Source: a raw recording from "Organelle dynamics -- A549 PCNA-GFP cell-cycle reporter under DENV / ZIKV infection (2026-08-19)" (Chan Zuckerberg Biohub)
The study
Live A549 human lung adenocarcinoma cells, endogenously tagged with PCNA-GFP, were left uninfected or infected with Dengue or Zika virus at MOI 5 (70,000 cells seeded per well) and imaged in 3D every 30 min on the mantis label-free and light-sheet microscope.

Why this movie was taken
It is one of 25 control fields, for comparison with 25 Dengue (B3) and 25 Zika (B4) fields; it was not chosen for its content and may be uneventful. Left: PCNA fluorescence (white), a reporter of DNA replication foci and S phase. Right: label-free phase of the same field, one plane. 67 frames, 5 to 38 h after the other wells were infected; this well received no virus. 0.227 µm per pixel; no printed clock or scale bar. The fluorescence is a projection that may not span the cells' whole depth, shown at gamma 0.55 with fixed contrast; the brightest parts can saturate. Bleaching, drift and focus are uncorrected. Fields of one well can overlap, so they are not independent replicates. Virtual-stain and tracking data are not shown.

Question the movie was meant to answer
How do PCNA signal, cell-cycle state and cell appearance behave over time in cells without virus?

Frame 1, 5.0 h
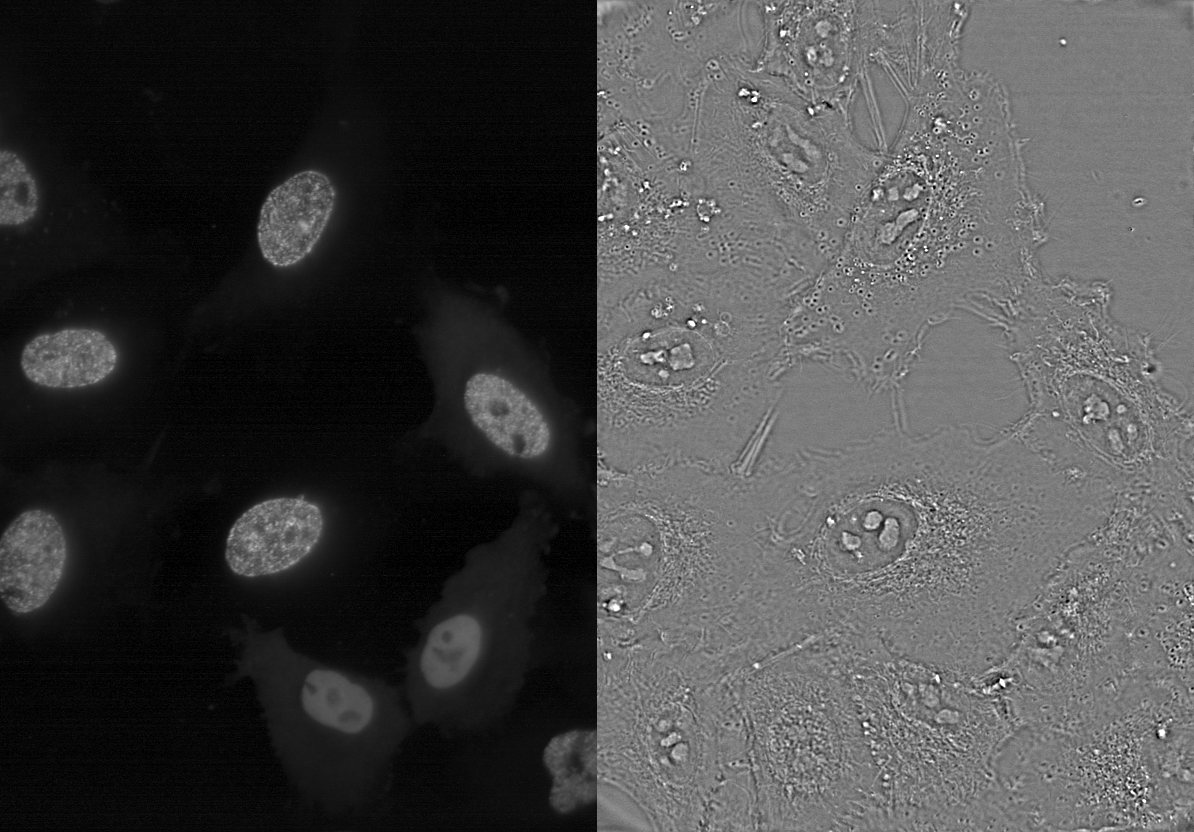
These are A549 lung carcinoma cells spread as a loose sheet with open gaps, carrying GFP on their own PCNA. PCNA is the ring-shaped clamp that holds DNA polymerases on the template. When loaded at clusters of active forks it appears as foci; otherwise it spreads through the nucleoplasm and is largely excluded from nucleoli. In other cells, many fine foci mark early S, foci at the nuclear rim and around nucleoli mark mid S, and fewer, larger foci mark late S. Without virus, the movie tests how these cells cycle, divide and age in culture, the baseline for Dengue and Zika.

At 5 h the population is unsynchronised but rich in replicating cells: seven of the nine tagged nuclei, some cut by the field edge, are filled with foci. The uppermost fully visible one also has a beaded rim, suggesting progress toward mid S, while the nucleus near the centre has coarser clusters. Two neighbours below have smooth nuclear PCNA with dark nucleoli and faint cytoplasmic signal, so they are outside S, in G1 or G2; one frame cannot say which. Several cells with clear nuclei and nucleoli in phase show almost no PCNA; they may be quiescent or lack the tag. Cells are flat, with granular perinuclear cytoplasm, and none is rounded for mitosis.

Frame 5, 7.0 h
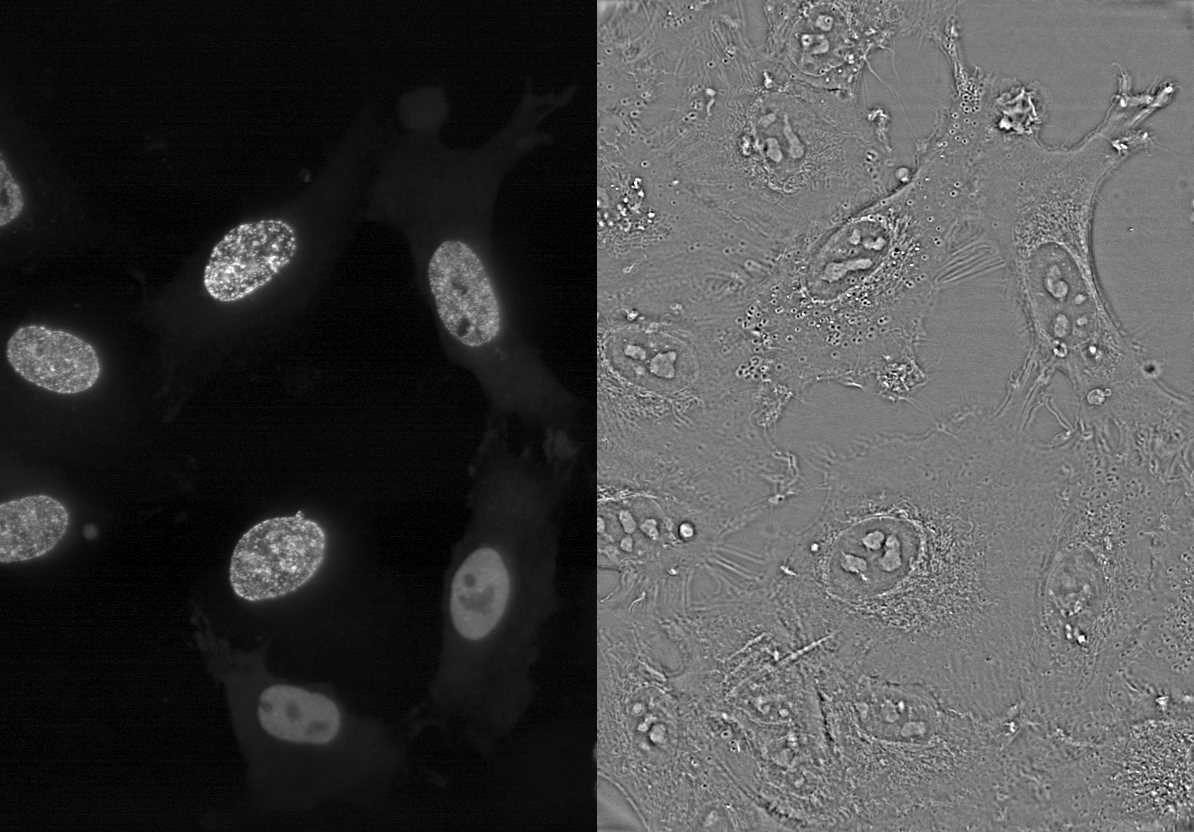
The uppermost complete tagged nucleus is moving through S phase. Over two hours its fine PCNA foci become fewer, brighter and coarser against a darker nucleoplasm, as expected when soluble clamp is loaded at clustered forks and replication shifts to later-firing chromatin, so it is probably in mid to late S. The central nucleus follows more slowly, with sharper foci and a beaded rim. The two smooth nuclei form no foci, so neither is replicating. Both enlarge by roughly 15-25% and brighten by roughly 20-40%, which leans toward late G1, because nuclear PCNA rises before S phase in other cells (PMC5464964); G2 is not yet excluded.

One cell near the bottom divided. Its nucleus already lacked clear nucleoli at 5 h, perhaps in prophase; it was rounded at 5.5 h, spread again by 6 h, and now appears as two adjacent daughter nuclei. It showed no PCNA signal throughout, so at least this dark cell was cycling and probably lacks detectable tag rather than being quiescent.

The right-hand tagged cell crawls into open space behind branching protrusions while its foci persist, so migration continues during replication.

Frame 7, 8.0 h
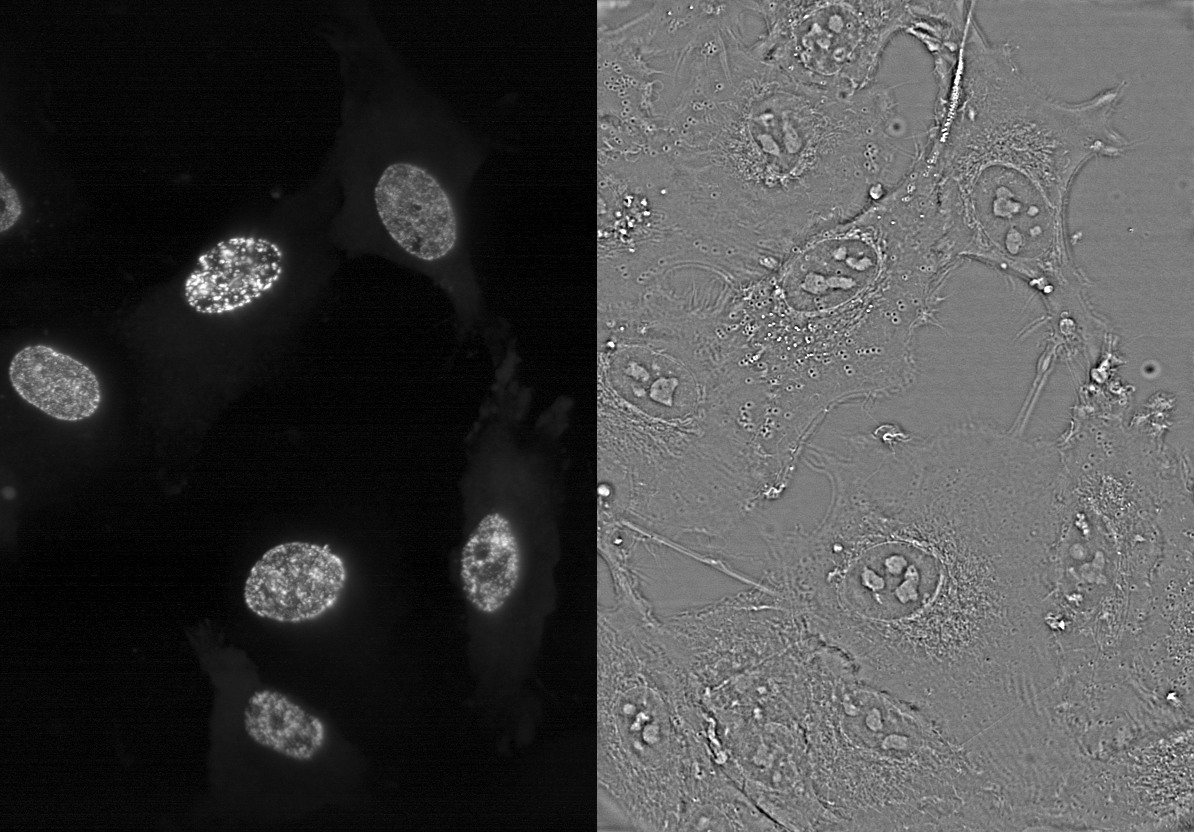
The two cells with smooth nuclear PCNA have entered S phase, which settles the open question: they were in G1, not G2. Within one 30-minute step, by 7.5 h, both nuclei change from diffuse PCNA to dense foci around dark nucleoli, and the foci persist at 8 h. This fits origin firing and clamp loading onto new forks from the existing soluble pool. Repair can also gather PCNA, but nucleus-wide foci in two neighbours make replication likelier. Their close timing and small nuclei suggest sisters that inherited similar G1 lengths, though their birth was not filmed.

The uppermost of the earlier replicating nuclei concentrates its clamp into still brighter, more separate foci, as expected in later S. The central nucleus changes little.

The right-hand tagged cell pulls in its rear and moves up toward its neighbour; its nucleus becomes broader as the stretched body relaxes, while fine foci remain. At the left edge, another replicating cell crawls out of view, leaving thin retraction fibres.

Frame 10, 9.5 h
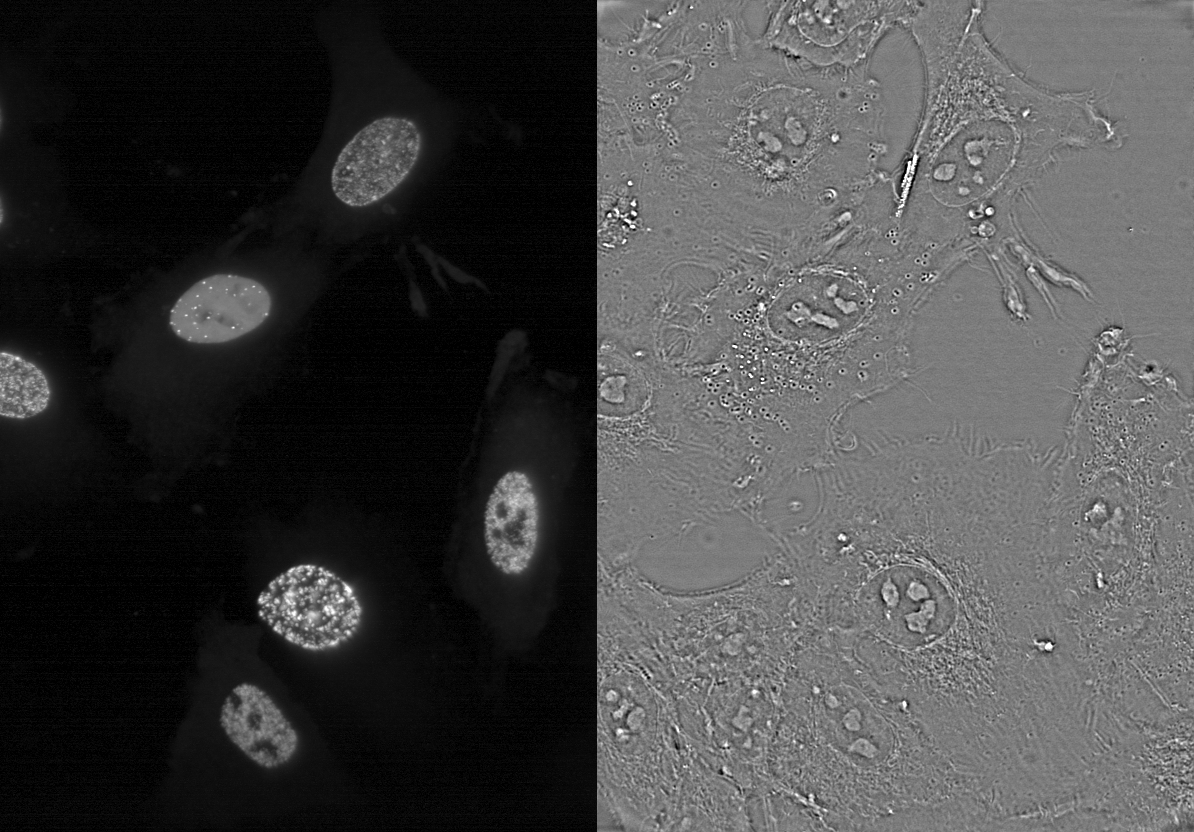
The most advanced replicating cell is completing S phase and entering G2. At 8.5 h its bright PCNA clusters still line the nuclear rim and nucleoli; by 9 h they thin to scattered points as diffuse nucleoplasmic signal rises, and at 9.5 h only a few remain. Signal moving from foci to nucleoplasm fits clamp unloading as the last forks terminate, probably by the ATAD5 complex, rather than degradation. Nucleoli and nuclear outline persist in phase, so it is not yet in mitosis. This supports the earlier late-S reading.

The central nucleus now advances clearly: coarser foci stand out from a darker nucleoplasm and ring the nucleoli, resembling the finishing nucleus about two hours earlier. The two recent entrants keep dense, nucleus-wide foci, consistent with early S.

The upper-right tagged cell lets go of its long tail, its nucleus turns, and by 9.5 h it has sent blade-like processes into the gap, perhaps along retraction fibres, while fine foci persist.

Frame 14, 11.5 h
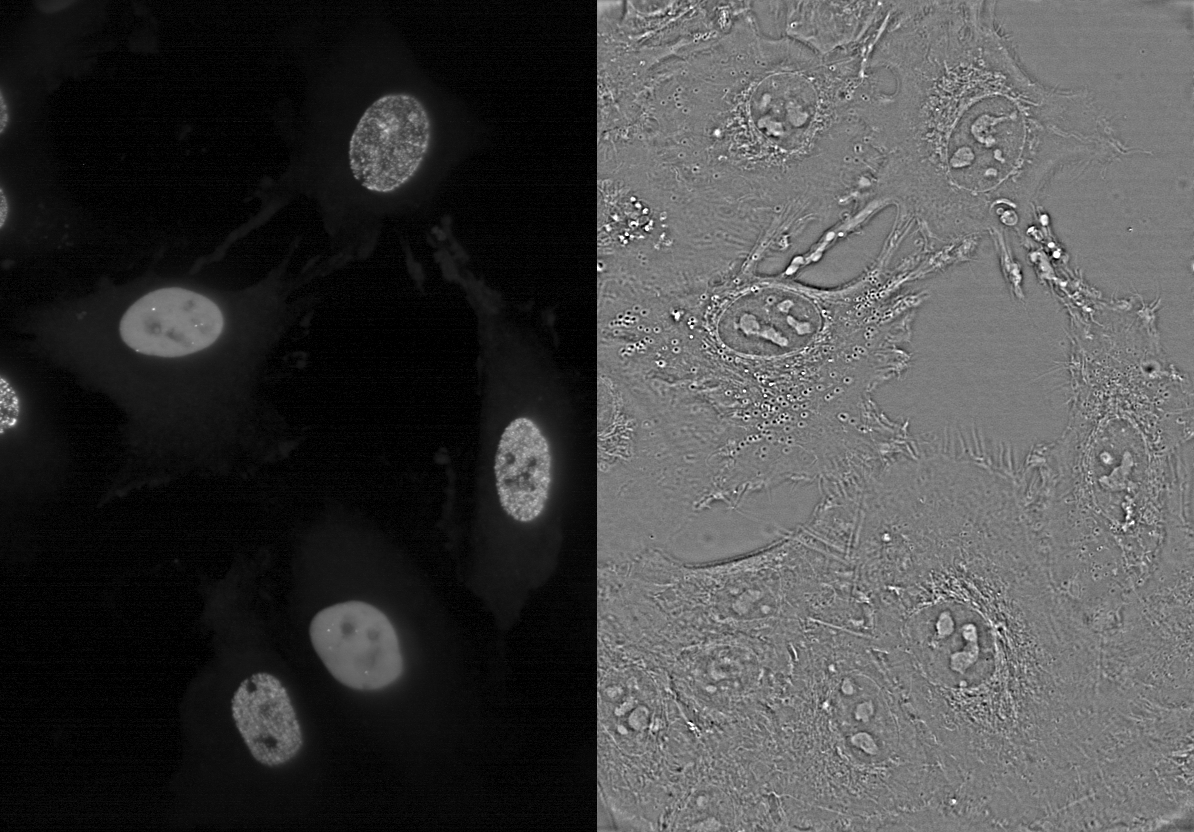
The central cell finishes S phase and becomes the second filmed to enter G2. At 10 h nearly all its visible PCNA sits in large clusters against dark nucleoplasm; by 10.5 h fewer foci remain, mostly along the rim and around nucleoli, and diffuse signal rises. By 11 h the nucleus is almost smooth, and its cytoplasm is faintly brighter too. This abrupt end, after hours of slow coarsening, fits the last fork clusters terminating nearly together and releasing their clamps. Nucleoli persist, so mitosis has not begun.

The first finisher still holds a few points two hours on, perhaps residual late replication or repair, so its S/G2 boundary is not perfectly sharp. The upper-right nucleus now gathers PCNA into coarser interior clusters, suggesting mid S. The two entrants keep dense, fine foci four hours into S.

The first finisher draws away from its upper neighbour, leaving taut strands across a new gap, while the right-hand entrant extends a process toward that same neighbour.

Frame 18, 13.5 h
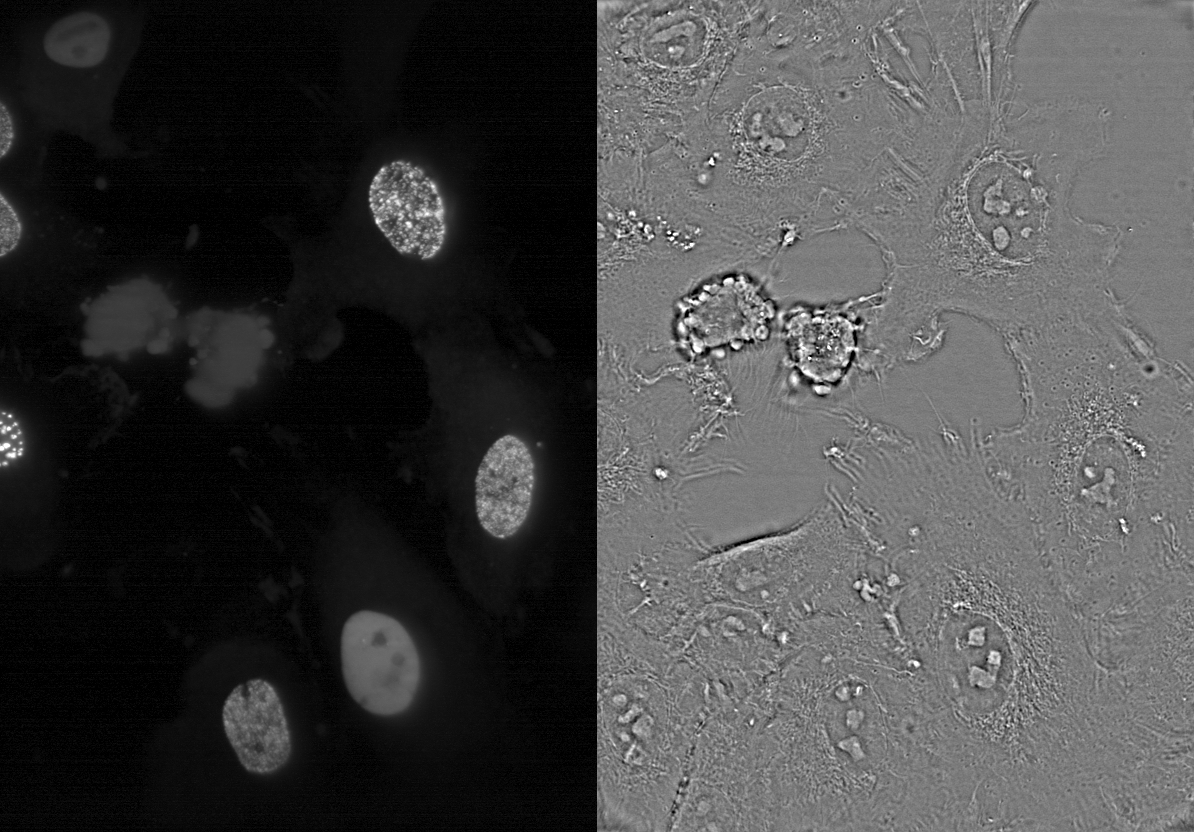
The first cell to finish S phase has divided, confirming that its smooth nucleus was in G2, which lasted roughly 3.5 h. At 12.5 h it is still flat, with PCNA confined to an intact nucleus that keeps a few points at its rim. By 13 h it has rounded up on taut retraction fibres, and PCNA fills the whole cell evenly. The nuclear envelope has broken down, so the dimmer signal mainly reflects clamp diluted into the cytoplasm, without needing degradation. By 13.5 h two similar-sized, blebbing bodies lie side by side, fitting cytokinesis, when cortical actomyosin commonly drives blebs. Apoptosis can also bleb, but this sequence favours division; respreading would confirm it. Neither daughter has yet regathered PCNA into a nucleus.

The central cell remains smooth in G2. The upper-right nucleus builds brighter, coarser foci, moving toward late S, while its cell spreads a lamella that meets the right-hand entrant. Both entrants still replicate after six hours.

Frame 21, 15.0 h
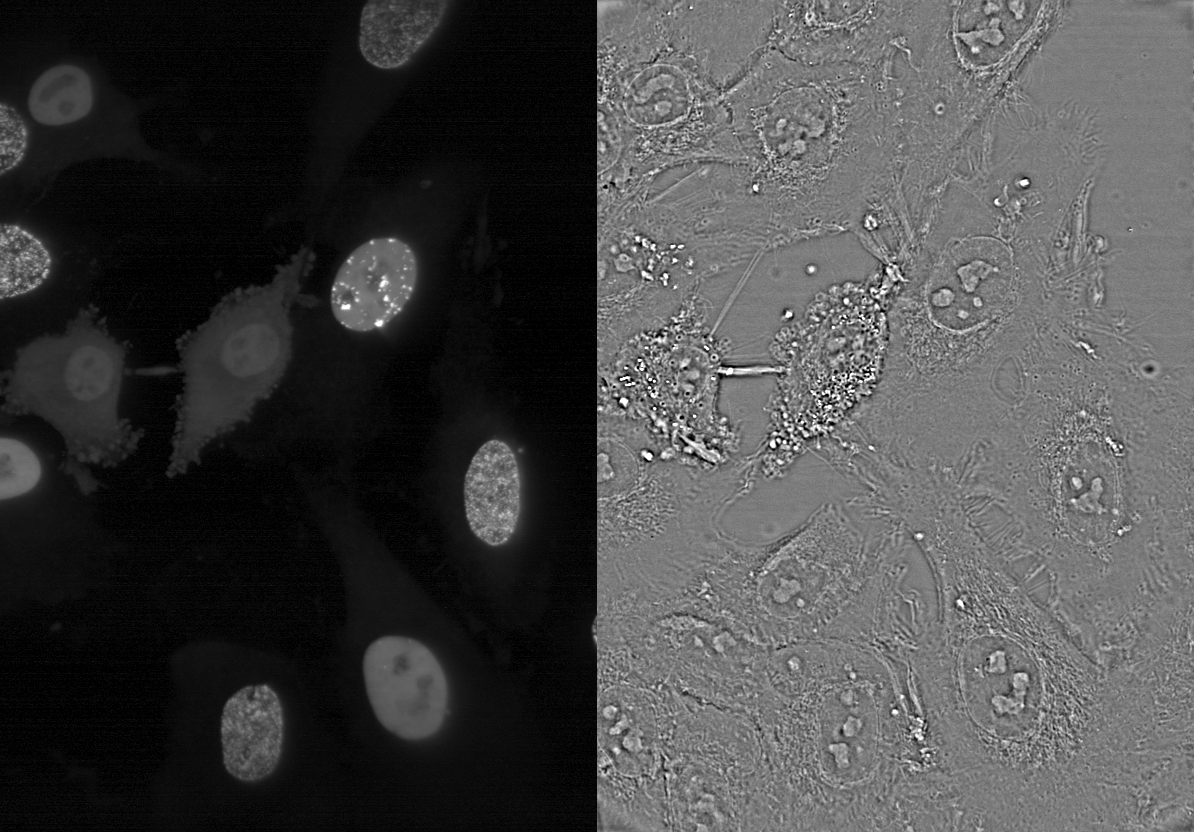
The two bodies respread as living daughters, confirming cytokinesis over apoptosis. By 14 h nuclei are re-forming, and by 14.5 h both show dark nucleoli, so envelopes have closed and early G1 has begun. PCNA returns only partly: each nucleus is then about 1.4 times as bright as its cytoplasm, probably because import is incomplete, though thick cytoplasm above and below also adds signal. The still-beaded daughters crawl apart, drawing their junction into a taut bridge by 15 h. The bridge carries PCNA signal, so abscission is probably unfinished.

The upper-right cell nears the end of S phase. Its clamp gathers into large clusters against dark nucleoplasm at 14.5 h; 30 minutes later diffuse PCNA has risen and only scattered rim and perinucleolar foci remain. A cell at the left edge made the same switch between 13.5 and 14.5 h, supporting an abrupt terminal release of clamps.

The central cell is still in G2 after about 4 h, longer than the first finisher, and both entrants still replicate.

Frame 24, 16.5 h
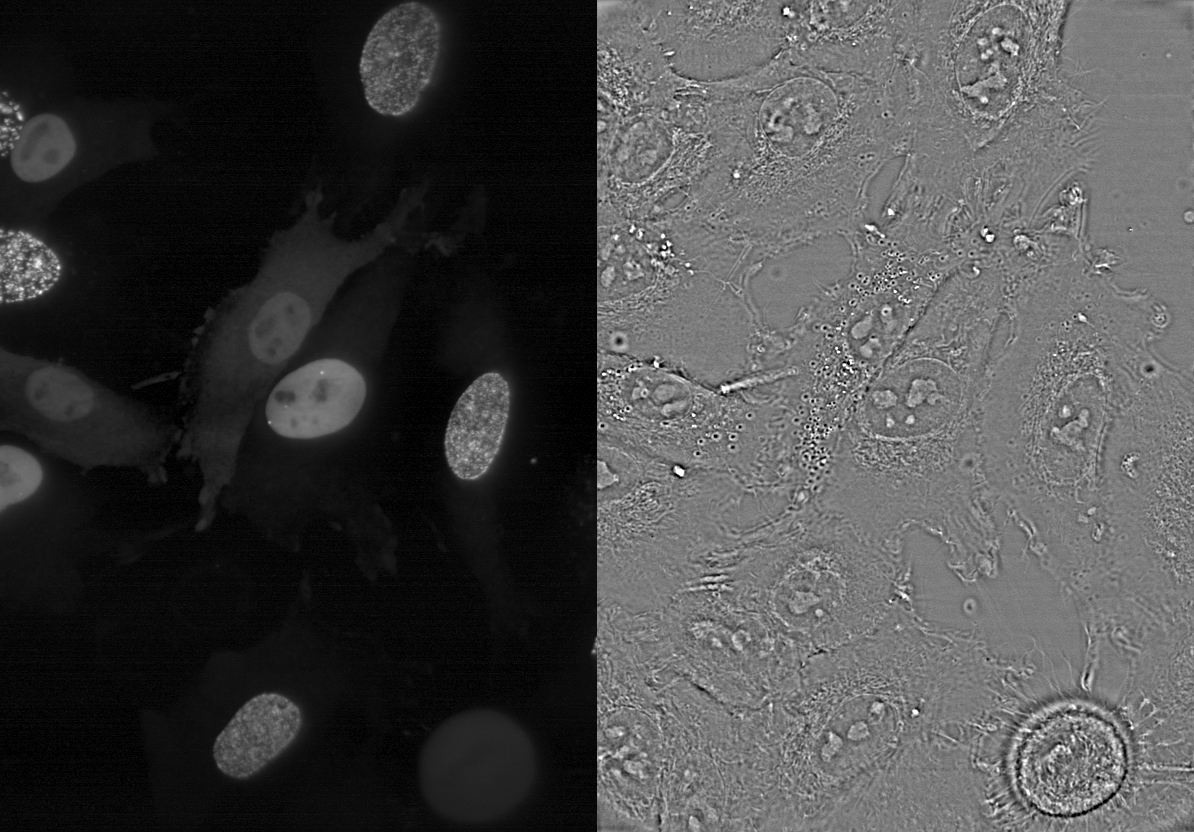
The central cell enters mitosis, ending a G2 of about 5 h against roughly 3.5 h for the first finisher. At 15.5 h its nucleus still holds PCNA, though the body is narrowing. By 16 h clamp fills body and tail alike, so the nuclear envelope has opened while the cell is still rounding. By 16.5 h it is a near-perfect sphere on retraction fibres, consistent with cortical actomyosin tension and raised internal pressure. Even PCNA hides the chromosomes, so metaphase cannot be confirmed.

The upper-right cell completes its switch to G2: its large foci are gone by 15.5 h, leaving a few rim points in a bright, smooth nucleus. It then moves down beside a daughter and spreads toward space left by the rounding cell.

The daughters lose most blebs and flatten. Their nuclear PCNA remains low, consistent with G1, and the bridge or its remnant persists. Both entrants still replicate after nine hours.

